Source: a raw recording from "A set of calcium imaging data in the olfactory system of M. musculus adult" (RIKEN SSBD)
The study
In vivo two-photon GCaMP imaging of the adult mouse olfactory system, from sensory neurons to mitral/tufted cells, comparing activity during nasal airflow (natural breathing, artificial sniffing or continuous flow) and during odors at several dilutions.

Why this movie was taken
It is one trial of a series pairing guaiacol or acetophenone with periodic or continuous airflow; it was not chosen for what it shows. Here: guaiacol 1:1000 with continuous airflow (both inferred from file labels; the odor itself may be pulsed). The signal is inferred to be from mitral/tufted cell dendrites in glomeruli; the GCaMP variant is not recorded. Both panels show the same 509 x 24 µm strip, 0.66 µm per pixel (enlarged 3x). Top, gray: fluorescence, fixed contrast, lightly smoothed. Bottom: dF/F against the mean of 47-52 s, 4 µm blur: black no change, red +30%, yellow +80%, white +150% or more, blue -25%, cyan -50%. There are 207 frames, 0.106 s apart, each the mean of 3 scans, covering 47.0-68.8 s of a 76 s recording. Stimulus times are not recorded; odor onset at about 54 s is only inferred from other trials. Motion and bleaching are not corrected and detector offset is not subtracted.

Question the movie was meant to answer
Does fluorescence along the strip change around the odor period under continuous airflow and, if so, where, when and in which direction?

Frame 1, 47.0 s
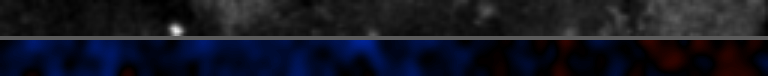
Mitral and tufted cells, the output neurons of the olfactory bulb, are probably what carries the GCaMP here. Each sends an apical dendrite into a glomerulus, where axons of sensory neurons sharing one odorant receptor release glutamate onto it. Periglomerular and short-axon cells inhibit both sides of that synapse, and granule cells inhibit the lateral dendrites deeper down, so output calcium can rise or fall during an odor. In other work many sensory neurons also respond to airflow pressure itself, and sniffing makes that drive rhythmic. Continuous flow should remove much of the rhythm, letting the trial ask what guaiacol adds to, or takes from, a steadily ventilated nose.

For now the dendrites are near rest, before the inferred odor time. Two broad, moderately bright neuropil patches, probably parts of glomeruli, are separated by dimmer tissue; a compact, very bright spot about 8 µm across may be a small cell body or a dendrite rich in indicator, and its brightness alone does not mean activity. Calcium signal sits slightly below the 47-52 s mean over more than half the strip and slightly above it in the brighter patch at the far end. These differences are weak and could be spontaneous or flow-driven fluctuation, noise or slight tissue motion.

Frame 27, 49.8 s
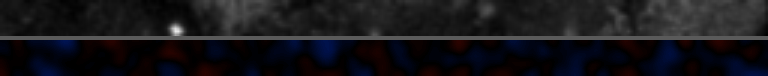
The presumed mitral and tufted dendrites are still at rest, their calcium wandering around a steady level. The slight deficit over more than half the strip had gone within half a second, which supports reading it as a passing fluctuation. Signal then sat weakly above the mean, on and off, in the glomerular patch beside the bright spot until about 49.2 s, averaging about 10% at its highest near 48.3 s, and dipped just below it afterwards. The far patch was raised by up to 8% at 47.2-47.6 s and then only flickered, and now nearly the whole strip is close to zero. All these swings stay well under 30%.

They often span tens of micrometres, so they are probably not just pixel noise. Spontaneous or flow-driven glutamate release onto many dendrites of one glomerulus could do this, but so could small tissue movements or a change in overall brightness. No regular rhythm stands out, as expected if continuous flow has removed the sniff-like drive. The compact bright spot holds its brightness, as expected of an indicator-rich but quiet structure. This wandering sets the level that a guaiacol response must exceed.

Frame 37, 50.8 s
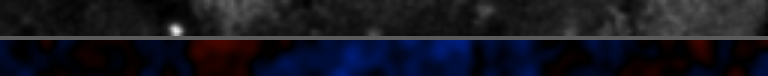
The presumed mitral and tufted dendrites are still in their pre-odor state, but their calcium now fluctuates in blocks that look like separate glomerular territories. From 50.0 to about 50.3 s, a stretch roughly 100 µm long, ending at the dark gap before the far patch, sits weakly above the mean while tissue on both sides sits at or below it; by 50.5 s it is back near baseline. The glomerular patch beside the bright spot stays slightly low from 50.1 to 50.6 s, then is weakly raised at 50.8 s, as the dim tissue next to it dips again.

Neighbouring blocks moving in opposite directions argue against a change in overall brightness. Dendrites sharing one glomerulus receive common glutamate input and are electrically coupled, so brief shared bursts, spontaneous or flow-driven, probably explain these rises. All remain under 30%, and slight axial movement is not excluded. The dim middle tissue flips sign repeatedly, so its dip is not evidence of inhibition.

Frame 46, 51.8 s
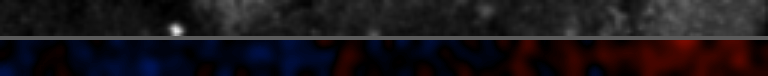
The dendrites in the dim middle of the strip, still before the inferred odor time, show the clearest calcium transient so far. A stretch about 100-135 µm long goes from below its mean at 50.8 s to above it by 51.0 s, stays raised through 51.4 s, averaging about 11% at its peak and reaching roughly 25% in a small part, and is back near baseline by 51.7 s. The glomerular patch beside the bright spot falls slightly as the middle rises, while the far patch joins only at 51.8 s, weakly and in a single frame.

The middle block rises as a unit while tissue on both sides stays at or below its mean, so it is probably a glomerulus of its own with low resting fluorescence, rather than just dim tissue between two glomeruli as I first described it. A shared burst of glutamate input, spontaneous or flow-driven, would fit. The bright spot and other landmarks stay put, arguing against sideways movement, but a small focus shift could still contribute.

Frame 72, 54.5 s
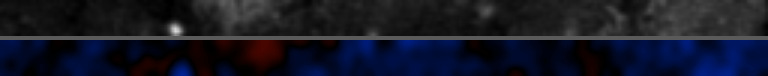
The mitral and tufted dendrites of the two brighter glomerular patches produce a brief shared rise before the inferred odor time. The far patch, whose rise at 51.8 s had lapsed by 52.0 s, rises afresh to about 9% at 52.1-52.2 s. The patch beside the bright spot is up from 52.0 s over about 65 µm and averages about 9% in the same two frames, while the middle block stays near its mean; both patches are back at or slightly below baseline by 52.7 s. Common airflow-driven input to two glomeruli could explain this, as could a coincidence or slight axial movement.

Calcium then sits slightly low along much of the strip until 53.6 s. Near the inferred onset, the middle and far blocks rise weakly at 54.1-54.2 s but are low again at 54.5 s, leaving one small focus raised at the edge of the patch beside the bright spot, on the side facing the middle block. Nothing yet stands out as a guaiacol response. The bright spot also dims slightly at 54.5 s, so a small focus shift could contribute to the widespread dip, which is not good evidence of inhibition.

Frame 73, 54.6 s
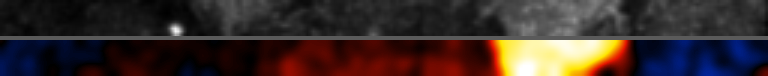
The mitral and tufted dendrites of one glomerulus have just switched on strongly, the first convincing candidate for a guaiacol response. Within one frame, about 0.1 s, a block about 80-90 µm long beside the dark gap before the far patch goes from just below its mean to roughly 80-150% above it over most of its area, far beyond the earlier wandering. Its previously dim neuropil visibly brightens, while the bright spot stays put and the far patch remains slightly low, arguing against sideways movement or an overall brightness change.

The fast, nearly simultaneous rise and sharp borders fit synchronous glutamate release from sensory axons sharing a receptor, with electrical coupling probably helping recruit the dendrites together. The timing fits the inferred odor onset. Neighbouring tissue toward the bright spot rises only about 10%, perhaps from smaller input or out-of-focus light. The responding block is the one that rose weakly at 50.0-50.3 s, and the middle block that flickered alone at 51.0-51.4 s lies next to it and is barely raised, so these are probably two separate glomeruli.

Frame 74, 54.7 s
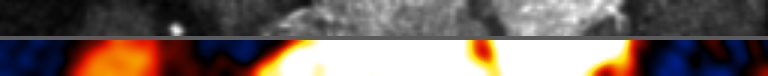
The presumed guaiacol response has spread to more glomeruli within about 0.1 s. The mitral and tufted dendrites of the neighbouring middle block, about 130 µm long, jump from a weak rise to more than 150% above their mean, and the first responder also passes 150% across most of its area. A narrow, dark strip between them responds much less, so these are probably two glomeruli separated by periglomerular tissue. The weak rise I put down to smaller input or stray light was more likely the start of this second response.

A third block, about 55 µm long on the other side of the bright spot, rises from near baseline to about 40-50%. Sensory axons with different receptors probably reach threshold at slightly different times as odor arrives, and excite their glomeruli to different degrees. The patch beside the bright spot and the far patch stay near or slightly below their means, so the response is selective; such small deficits do not establish inhibition.

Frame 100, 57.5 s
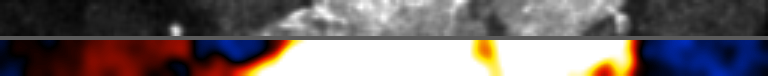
The mitral and tufted dendrites of the two strongly responding glomeruli are driven in regular pulses, one about every 0.6 s, rather than held at a steady level. Both mostly stay above 150%, where dF/F no longer resolves amplitude, but their raw fluorescence peaks near 54.9, 55.5, 56.0, 56.6 and 57.3 s. Between peaks they lose a quarter to a third of their rise at first and about 40-45% later, then regain nearly all of it. So fast a fall means that calcium and GCaMP recover within a few tenths of a second, and that glutamate release is renewed in each cycle.

The third block pulses in step but nearly empties each time: its peaks shrink from about 55% to 40%, 31% and then 25%, with troughs near 5-10%. Sensory adaptation or growing local inhibition could explain the decline. No such rhythm preceded the response, so guaiacol probably arrives in pulses. In other work mitral and tufted cells follow odor pulses at 2-20 Hz [PMC9145232].

The far patch moves the other way, below its mean in every frame from 54.8 s and by about 9% on average. That lasts longer than any earlier dip and makes lateral inhibition plausible, though slow bleaching or focus drift is not yet excluded. The core beside the bright spot is low less consistently.

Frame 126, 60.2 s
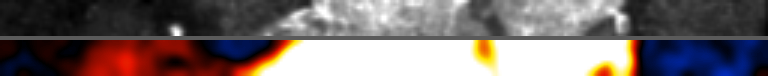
The mitral and tufted dendrites of the two strong glomeruli still follow the 0.6 s pulses almost 6 s after the response began. Peaks recur near 57.9, 58.5, 59.1, 59.7 and 60.2 s; the dip at 58.9 s, when parts of each fall below 150%, is an ordinary trough. Peak fluorescence has sagged by only about a tenth since onset, so sensory axons keep releasing glutamate with little loss from pulse to pulse.

The third block fires with every pulse, reaching 20-25% and falling to about 2-5% in between, so its response is weak but has stopped shrinking. The shared timing fits pulsed odor reaching all three receptors together.

The far patch stays 3-13% below its mean throughout, and its dips tend to follow each peak of the strong glomeruli by less than 0.1 s. The bright spot creeps slowly, by a few tenths of a micrometre, without pulsing, and the darkest tissue does not dim, so movement or a shift in overall signal level explains the far deficit poorly. Inhibition through short-axon, periglomerular or granule cells is now the better explanation, though the movie does not report inhibition directly. The core beside the bright spot is only weakly and unsteadily low.

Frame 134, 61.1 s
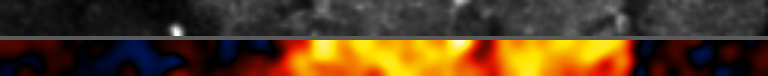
The mitral and tufted dendrites of both strong glomeruli now lose their pulsed drive, about 6 s after the response began. Their last peak comes at about 60.3 s, and the next, due near 60.9 s, does not appear: both keep falling through 60.7 s, the first responder slightly ahead of the middle block, to roughly 40-85% above their means at 61.0-61.1 s. The third block goes from about 20% to baseline by 60.6 s. Odor offset, ending glutamate release, probably explains this shared fall, with calcium clearance and GCaMP unbinding shaping the slope.

The far patch moves the opposite way: about 13% low at 60.3 s, it is back at its mean by 60.7 s and then hovers there. Bleaching would not reverse, and the bright spot has not returned to its earlier position, so tissue drift does not explain the recovery. Release from lateral inhibition as the neighbours fall is therefore the likelier cause, although axial movement cannot be wholly excluded. The core beside the bright spot also loses its weak deficit.

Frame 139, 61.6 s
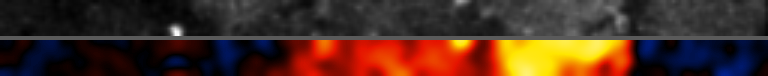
The mitral and tufted dendrites of the two strong glomeruli now part ways. The first responder reverses its fall: its calcium climbs again from 61.1 s, peaks at about 125% on average at 61.3 s, with parts above 150%, then sags to roughly 60-100% by 61.6 s. The middle block keeps declining throughout, to about 20-40% over most of its area, and the third block stays near baseline.

A rebound this fast needs new calcium entry, so my account of a shared fall followed by simple clearance was incomplete. It peaks about 1 s after the last odor pulse, off the 0.6 s beat, which argues against one more ordinary pulse. Residual odor could still drive the more sensitive receptor's axons, or the dendrites could burst as inhibition lifts; the movie cannot separate these. The rise stops at the first responder's borders and landmarks hold still over these frames, arguing against movement.

The far patch stays close to its mean, only about 4% low in the last frame, so its recovery at the end of the odor response holds. The core beside the bright spot dips by about 10% at 61.3-61.5 s, within its earlier wandering, so any release from inhibition is not general.

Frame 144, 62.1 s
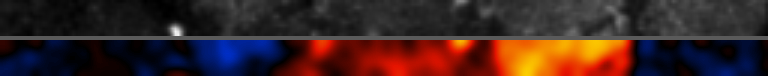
The mitral and tufted dendrites of the first responder make a second, smaller rise before losing their rebound. Their calcium eases to about 66% on average at 61.7 s, regains about 75% by 61.9 s, roughly 0.6 s after the rebound's peak, and falls to about 50% by 62.1 s. The second rise suggests that some excitation lasted beyond the main fall, perhaps from residual odor on a sensitive receptor or a weakening burst. The middle block decays slowly and smoothly to about 10-30%, as expected of calcium clearance and GCaMP unbinding with little renewed drive. A compact focus at its border stays brighter, possibly a dendrite or cell body with slower clearance.

The patch beside the bright spot drops as a block about 50-60 µm long at 62.0-62.1 s, reaching roughly 10-15% below its mean. Inhibition driven by the first responder should ease as that glomerulus quiets, unless it lags. A shared loss of flow-driven input could lower both, though the far patch stays only weakly low. Two frames cannot settle this, and slight axial movement remains possible.

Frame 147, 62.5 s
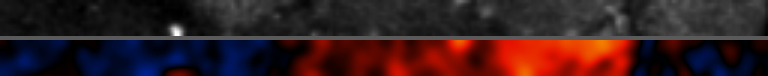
The mitral and tufted dendrites of the first responder now decay steadily with no further rebound: their calcium falls from about 50% above the mean to about 33% on average by 62.5 s. The smooth course suggests that the extra excitation behind the rebound has largely ended, leaving calcium clearance and GCaMP unbinding to set the pace. The middle block, already further along, drifts down more slowly to about 12%, as expected near the tail of a decay. The compact focus at its border fades too while staying above its surroundings, so it may simply have started its decline from a higher level rather than clearing calcium more slowly.

The patch beside the bright spot recovers about half of its dip within 0.2 s, then stays weakly low, while the first responder keeps falling. That argues against a sustained shared loss of flow-driven input and makes the deepest part of the dip look like a passing fluctuation, though easing inhibition remains possible. The far patch returns close to its mean.

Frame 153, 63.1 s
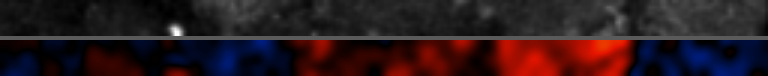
The mitral and tufted dendrites of the first responder keep losing calcium, but in steps rather than the steady decay I described last time. Their signal eases by 62.6 s, rises a little at 62.8 s, mostly on the side facing the middle block, then drops to about 20-25% above the mean by 63.1 s. A little residual glutamate release could slow the decline, but the far patch also edges up to its mean at 62.8-62.9 s and slips low again afterwards, so shared flow-driven input or a small focus shift is equally possible.

The middle block settles to about 5-15%, and its compact border focus fades toward its surroundings, which further weakens the case for slower clearance there. The narrow strip between the two glomeruli is near baseline, supporting a real boundary.

The patch beside the bright spot stays weakly low although both strong glomeruli have quieted. Inhibition tied directly to their activity would be expected to ease, and the bright spot has crept about half a micrometre since before the odor, so slow drift now looks at least as likely here.

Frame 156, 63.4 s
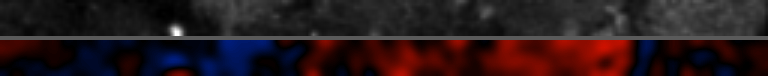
The mitral and tufted dendrites of the first responder come closer to rest, with calcium falling from roughly 20-25% to about 15% above the mean. Most of the drop comes by 63.3 s, with little further loss by 63.4 s. This fits late calcium clearance and GCaMP unbinding with little renewed drive, although small inputs could still make the decline uneven. The middle block stays near 7%, about half the first responder's level, so the two glomeruli that differed sharply during the rebound have drawn closer without becoming equal.

The far patch rises from weakly low to just above its mean by 63.2 s and stays there as the first responder falls. These opposite changes weaken the shared flow-driven input I suggested last time; a passing fluctuation or a small focus shift could explain them. The patch beside the bright spot stays low, and uniform bleaching cannot explain both patches. All these deficits remain within earlier wandering.

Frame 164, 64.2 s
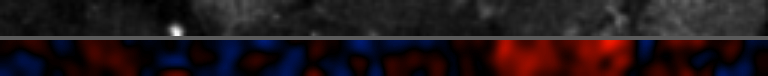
The mitral and tufted dendrites of the middle glomerulus are back at rest about 10 s after the response began: calcium falls from about 7% above the mean at 63.4 s to a patchwork around zero by 64.1-64.2 s. The first responder keeps a tail of roughly 10-15%. Its later rebound probably explains part of the lag, though a tail that stops falling more likely needs weak residual glutamate release.

That tail becomes uneven: both sides of the first responder stay raised while a spot between them repeatedly sinks to about 5-10%, and close to baseline in parts. A brighter resting structure lies there, so a smaller fractional change need not mean a quieter dendrite.

The patch beside the bright spot loses about half of its deficit by 63.7 s and is around or slightly above its mean at 64.0-64.1 s, before slipping slightly low again. Bleaching would not recover; spontaneous fluctuation, delayed easing of inhibition or a small focus shift remain possible. The far patch wanders around its mean, up to about 7% above it at 64.0 s.

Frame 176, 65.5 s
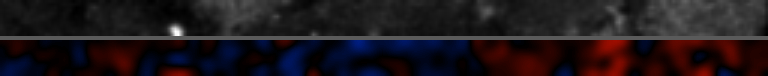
The mitral and tufted dendrites of the first responder still hold a small calcium tail 11 s after the response began, but it is shrinking unevenly. The glomerulus flickers around 10-18% above its mean until about 64.8 s. The side facing the middle block then sinks to roughly 5% by 65.5 s, while the side near the dark gap stays near 12%. Weak residual input could explain so long a tail.

The bright spot carries a steady pair of opposite signals, low on one side and raised on the other, as expected if tissue has crept by about half a micrometre since the 47-52 s reference. Landmarks that hold still from frame to frame therefore do not exclude slow drift, and some unevenness in the tail may be displaced structure.

The middle block slips weakly below its mean across most of its length at 65.5 s. Post-odor suppression is possible, but the same block dipped before odor. The far patch flickers weakly above its mean at 65.0 and 65.5 s.

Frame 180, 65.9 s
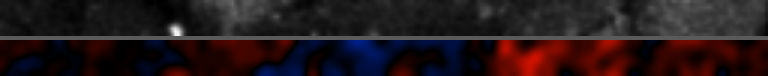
The mitral and tufted dendrites of the first responder gain calcium again, so the tail I described as shrinking is not simply clearing. The side facing the middle block, which had sunk to roughly 5% above its mean, climbs over several frames to about 16% by 65.9 s, with the strongest parts near 25%, while the side near the dark gap stays near 12%. A climb lasting several frames needs some new calcium entry, probably from spontaneous or flow-driven glutamate release, or a trace of residual odor. The bright spot's paired signal barely changes, giving no sign of a further sideways shift, but axial movement remains possible.

The middle block stays weakly low, so the renewed input is not shared with its strongest partner. The patch beside the bright spot falls about 10% below its mean at 65.7 s, then is weakly raised by 65.9 s. So brief a swing is poor evidence of inhibition. The far patch flickers at or just above its mean.

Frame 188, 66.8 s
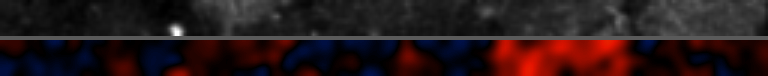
The mitral and tufted dendrites of the first responder are being re-excited in small bursts 12 s after the response began. On the side facing the middle block their calcium peaks at about 20% above the mean at 66.0 s, falls to about 10% by 66.3-66.5 s, then climbs over the next few frames to about 20% across nearly the whole glomerulus. Even the spot between its two sides, near baseline at 66.4-66.5 s, joins in, as expected of input shared across coupled dendrites.

The fall within about 0.3 s fits the quick recovery between odor pulses, so slow clearance is an unlikely cause of the long tail; repeated weak glutamate release, spontaneous, flow-driven or from residual odor, explains it better. The middle block stays mixed to weakly low. The patch beside the bright spot is raised at 66.0 and 66.7 s, so some drive or a small axial movement may be shared. Two peaks do not establish a rhythm.

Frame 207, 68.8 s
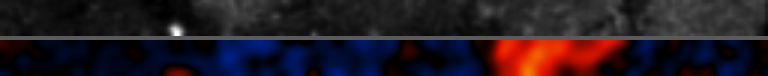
The mitral and tufted dendrites of the first responder are still being re-excited as the movie ends, 14 s after the response began. On the side facing the middle block their calcium eases to about 16% above the mean by 67.3-67.4 s, reaches about 20-24% in uneven bursts between 67.5 and 68.4 s and sags by 68.6 s. It then jumps to about 33% on that side, with the brightest structure near 50%, its highest level there since about 62.8 s. Part of the side near the dark gap stays near baseline, so coupling does not recruit the whole glomerulus equally. The whole tail has grown since 65 s, which passive clearance cannot do.

The patch beside the bright spot seems to follow some of these swings, but over the last few seconds its changes are unrelated to them, and in the final frame it and the middle block are weakly low. The last jump is therefore probably local glutamate release, spontaneous or from residual odor.

Overall, two glomeruli respond strongly and one weakly to 0.6 s pulses near the inferred odor time, the far patch falls slightly for the same 6 s, and only the first responder stays clearly active afterwards. Lateral inhibition would explain the far fall but is not shown directly.

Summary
Sensory axons sharing a receptor converge on a glomerulus and excite mitral and tufted dendrites, the presumed GCaMP source here, while local interneurons can restrain them. From 47.0 to 54.5 s the dendrites show only weak fluctuations, under 30%, often shared across a patch and without a rhythm. At 54.6 s one glomerulus jumps to about 80-150% above its mean. A neighbouring glomerulus exceeds 150% at 54.7 s, when a third block rises to 40-50%. All three then follow ten pulses 0.6 s apart until about 60.3 s. The strong glomeruli lose up to half of their rise between pulses; the third nearly empties, and its peaks shrink from 55% to 20-25%. Odor probably arrives in pulses within the continuous flow. The far patch is low throughout the response, by about 8%, and returns to its mean by 60.7 s. After the last pulse the first responder rebounds at 61.3 s while the middle block falls to rest by 64.2 s. The first responder keeps a small tail that grows again, to about 33% on one side at 68.8 s.

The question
Yes. Fluorescence rises strongly in two neighbouring glomeruli and weakly in a third block from 54.6-54.7 s, in pulses, until about 60.3 s. It falls modestly in the far patch over the same 6 s, in every frame from 54.8 to 60.5 s and by 3-14%, against brief dips before. A repeat of this trial shows the same rises, pulses, far fall and rebound. Acetophenone evokes a different balance across the same strip, so the pattern depends on odor. The pulses are absent before and after the response, whereas a periodic-airflow trial shows the 0.6 s rhythm before odor too. Still missing are recorded odor times and an airflow-only trial, and dF/F clips at 150%; raw fluorescence suggests peaks near 300%.

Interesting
1. The first responder rebounds about 1 s after the last pulse, off the 0.6 s beat, and is re-excited through 68.8 s. The repeat does the same; the two acetophenone trials examined lack a comparable rebound. Residual odor on a sensitive receptor or intrinsic bursting as inhibition lifts could explain it. I am confident of the difference, not its cause. Measured odor clearance, several dilutions and block of GABA receptors would test it.

2. The first responder leads the middle block by about one frame at onset, also in the repeat and with acetophenone, yet in later guaiacol pulses the two run within about 0.02 s of each other. A higher sensitivity that matters mainly at the first arrival of odor could set this order; moderate confidence, because 0.1 s sampling is coarse. Faster imaging of sensory axons and dendrites would show where the lead arises.

3. The far patch falls while its neighbours respond, deepest just after each pulse, and recovers as they stop. The darkest tissue does not dim, and the bright spot drifts slowly without pulsing and does not return, which argues against a signal offset, bleaching or sideways drift. Lateral inhibition is the best explanation, with moderate confidence. In other work suppression of mitral and tufted calcium was rare under slow artificial inhalation and hard to see where baseline activity is low [PMC6597857]. A calcium-insensitive marker and local block of GABA receptors would test it.

